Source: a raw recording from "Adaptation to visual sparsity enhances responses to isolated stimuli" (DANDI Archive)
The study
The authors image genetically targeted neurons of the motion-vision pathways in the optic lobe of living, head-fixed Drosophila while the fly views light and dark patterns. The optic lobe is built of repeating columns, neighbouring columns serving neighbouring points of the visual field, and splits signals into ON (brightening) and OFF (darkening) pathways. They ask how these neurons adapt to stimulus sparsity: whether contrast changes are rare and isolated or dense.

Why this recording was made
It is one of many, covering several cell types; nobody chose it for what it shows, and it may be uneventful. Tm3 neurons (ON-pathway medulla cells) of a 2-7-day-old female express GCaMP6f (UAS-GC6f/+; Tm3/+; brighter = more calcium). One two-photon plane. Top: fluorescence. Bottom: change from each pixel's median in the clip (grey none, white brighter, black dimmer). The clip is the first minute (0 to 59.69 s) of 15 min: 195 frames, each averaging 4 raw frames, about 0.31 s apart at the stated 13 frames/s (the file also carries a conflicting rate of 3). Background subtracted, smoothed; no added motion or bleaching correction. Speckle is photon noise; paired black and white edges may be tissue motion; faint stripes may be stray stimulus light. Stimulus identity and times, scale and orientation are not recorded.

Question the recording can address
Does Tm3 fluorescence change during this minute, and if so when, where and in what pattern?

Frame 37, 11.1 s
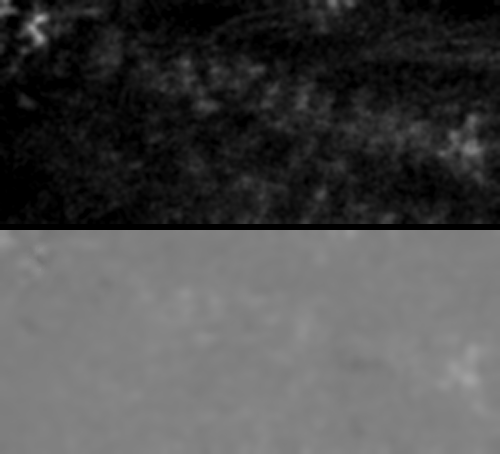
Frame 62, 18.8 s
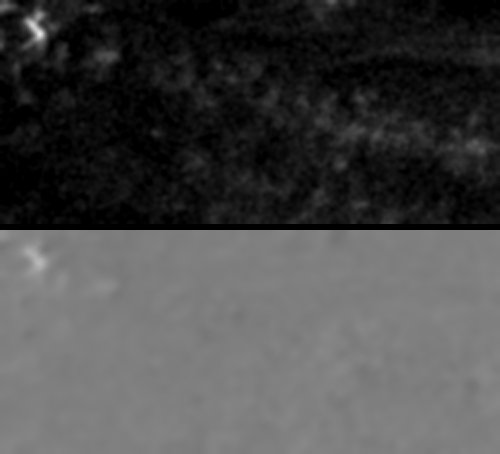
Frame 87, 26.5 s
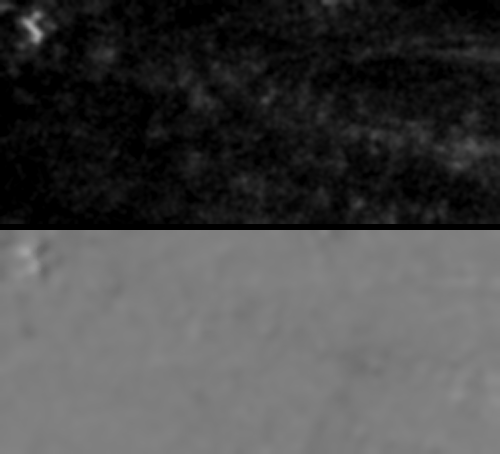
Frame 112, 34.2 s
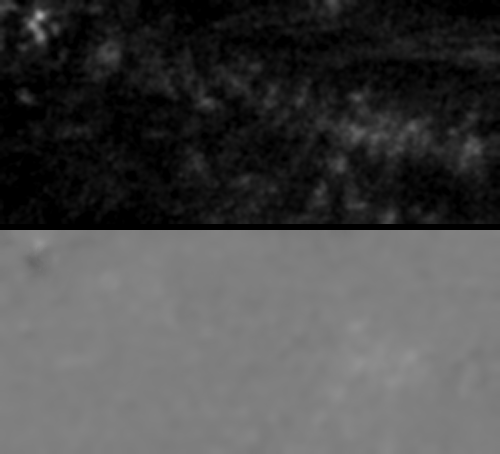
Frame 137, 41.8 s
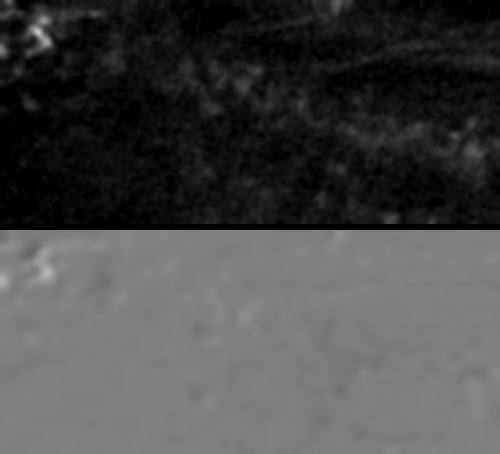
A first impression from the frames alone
One small group of far-half processes fires three times between regular passes. Seen: the same compact group brightens at 23.4-24.0, about 27.1-27.4 and 28.6-28.9 s while most of the band stays level. The deeper partners rise with it, doubling in the last two flares. A repeated shape in place argues against displacement. Inference: one or a few Tm3 cells receive a small local stimulus, or are active without one. Isolated events of this kind matter to a study of sparse versus dense contrast, because they could be mistaken for sparse-stimulus responses.

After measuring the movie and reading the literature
A small Tm3 patch flares between stimulus passes
In one fly, a small patch of Tm3 motion-pathway cells lit up three times in about five seconds while most of the layer stayed level; the flares are real, but the cause could not be tested because the stimulus is not recorded.

Cause is untested: it would need the stimulus history, a dark period or the remaining 14 minutes, none of which is available. What is seen is a local flare. Tm3 cells form a retinotopic sheet, so a patch brightening alone should mean either that one patch of visual space changed or that a few cells became active by themselves.

All 3 of 3 reported flares are there. A terminal pair rose by 108%, 183% and 171% over its local baseline at 23.4-24.0, 27.1-27.4 and 28.6-28.9 s, with the punctum and branch beneath it, while left and right band stayed level. Flares 2 and 3 are two peaks of one episode. Flare 1 also took in mid-band cells, perhaps spreading along the band, but the lag is about one averaged frame. Membership varies: the left deep punctum barely joined flare 2. At a lower threshold the patch has 7 off-pass peaks, not 3, yet above 0.8 the peaks are concentrated there: 3 at this one of 13 sites. Translation explains under 5% of the flare images; local focus change is unlikely but not excluded. Frame averaging blurs timing and could not create the flares.

Comparison between movies cuts both ways. Of two other Tm3 movies, one shows two compact off-pass flares, and one is dominated by whole-field changes. Mi1 shares the 6.15 s pass times, so an unseen stimulus between passes might have shown in both. It did not: off-pass activity is uncorrelated over 91 frames (r = -0.02, p = 0.51), and Mi1 was slightly dim during flares 2 and 3. This counts against a wide shared drive, but not against a small local one that the Mi1 columns did not see. I therefore lowered the local-stimulus explanation from 60% to about 50%.

Intrinsic activity, about 32%, is the main rival. Flares 2 and 3 exceed the patch's response to 8 of 8 passes after 12 s, and flare 1 exceeds 7 of 8, with no fixed phase. Self-generated visual input is about 10%.

The nearest opened source, the dandiset abstract, reports positive responses to sparse stimuli; the nearest opened paper, PMC6823504, used full-field stimulation of Mi1. Neither shows a single patch flaring between passes, and the source paper itself could not be read. What is left as new is one such patch in one fly, cause unknown. Interest is modest: small local Tm3 responses are expected in this experiment, and only alignment with the stimulus file over the full recording could make more of it.

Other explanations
1. Intrinsic or state-driven local Tm3 activity (about 32%). For: flares 2 and 3 (+1.83, +1.71) exceed the group's response to all 8 of 8 passes after 12 s (0.13-1.13), flare 1 (+1.08) exceeds 7 of 8; no fixed phase in the cycle; off-pass peaks concentrate at one patch; no Mi1 counterpart. Against: no darkness record; what was shown between passes is unknown.

2. Self-generated visual input, such as eye or retina movement, or a leg or reflection (about 10%). Against: eye movement should affect the whole band, and left and right band stayed level. Not testable without behaviour video.

3. Displacement or focus change (about 5%). Against: translation gradients explain 0.4-4% of the flare images; shifts explain 8% of the terminal trace; the largest nearby shift (1.8 px, frame 85) gave no flare. For: footprints resemble the mean image (r 0.69-0.73), as a brightness gain or a local focus change both would; a purely local axial movement is not excluded.

4. Noise, stray light or repeated frames (about 3%). Against: z 4.6-8.9 in several ROIs over consecutive frames, structured footprint, no duplicated frames. The dark ROI was not flat, but it was 1 to 4 noise units BELOW its median in the flares, a slow drift of the wrong sign.

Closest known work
Nearest opened source: the dandiset 001205 record and abstract (no PMC id). Same recordings; positive responses of early visual neurons to sparse stimuli are the expected kind of event. Left over: one patch flaring repeatedly between passes, more strongly than to passes, which the abstract neither reports nor rules out.
Nearest opened paper: PMC6823504 (passages). Stochastic stimulation of fly Mi1, two-photon at about 13 Hz. Differs: full-field stimulus, voltage and glutamate indicators, no local Tm3 calcium events.
PMC13211874 (opened, passages): inhibitory feedback in the fly motion pathway; searching it for 'Tm3', 'sparse' and 'spontaneous' gave only general sparse-coding discussion and references.
PMC7485980 (opened, passages): GCaMP6f in L2 with flashes; not Tm3, not local flares.
PMC3466426 (not opened, abstract only): blowfly medulla calcium responses; other species.
No paper on spontaneous Tm3 flares was found, but the ten searches cover open papers only.

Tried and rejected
Translation as the cause: rejected. Noise, saturation, duplicate frames: rejected. Shared stimulus test against Mi1: no off-pass correlation, not decisive. Phase-locking to the 6.15 s passes: flares fall outside the pass windows at differing phases. The first component detector missed visible local flares in rec_16123813, so its zeros were discarded; the second found them, but in the main movie it also returned parts of passes among its 10 detections (the three flares are 3 of these 10), so it is sensitive rather than specific.
Could processing have made it? Each frame averages 4 raw frames (0.31 s): this smears timing and hides the order of onset, but cannot create z 4.6-8.9 flares in one place lasting several frames. Smoothing can merge neighbouring processes, so the cell count is unknown. The median subtraction in the lower panel is not involved, since measurements came from the upper panel. The one-minute excerpt limits the count, and the bright first 5 s raises early baselines, so local baselines around the flares were used.

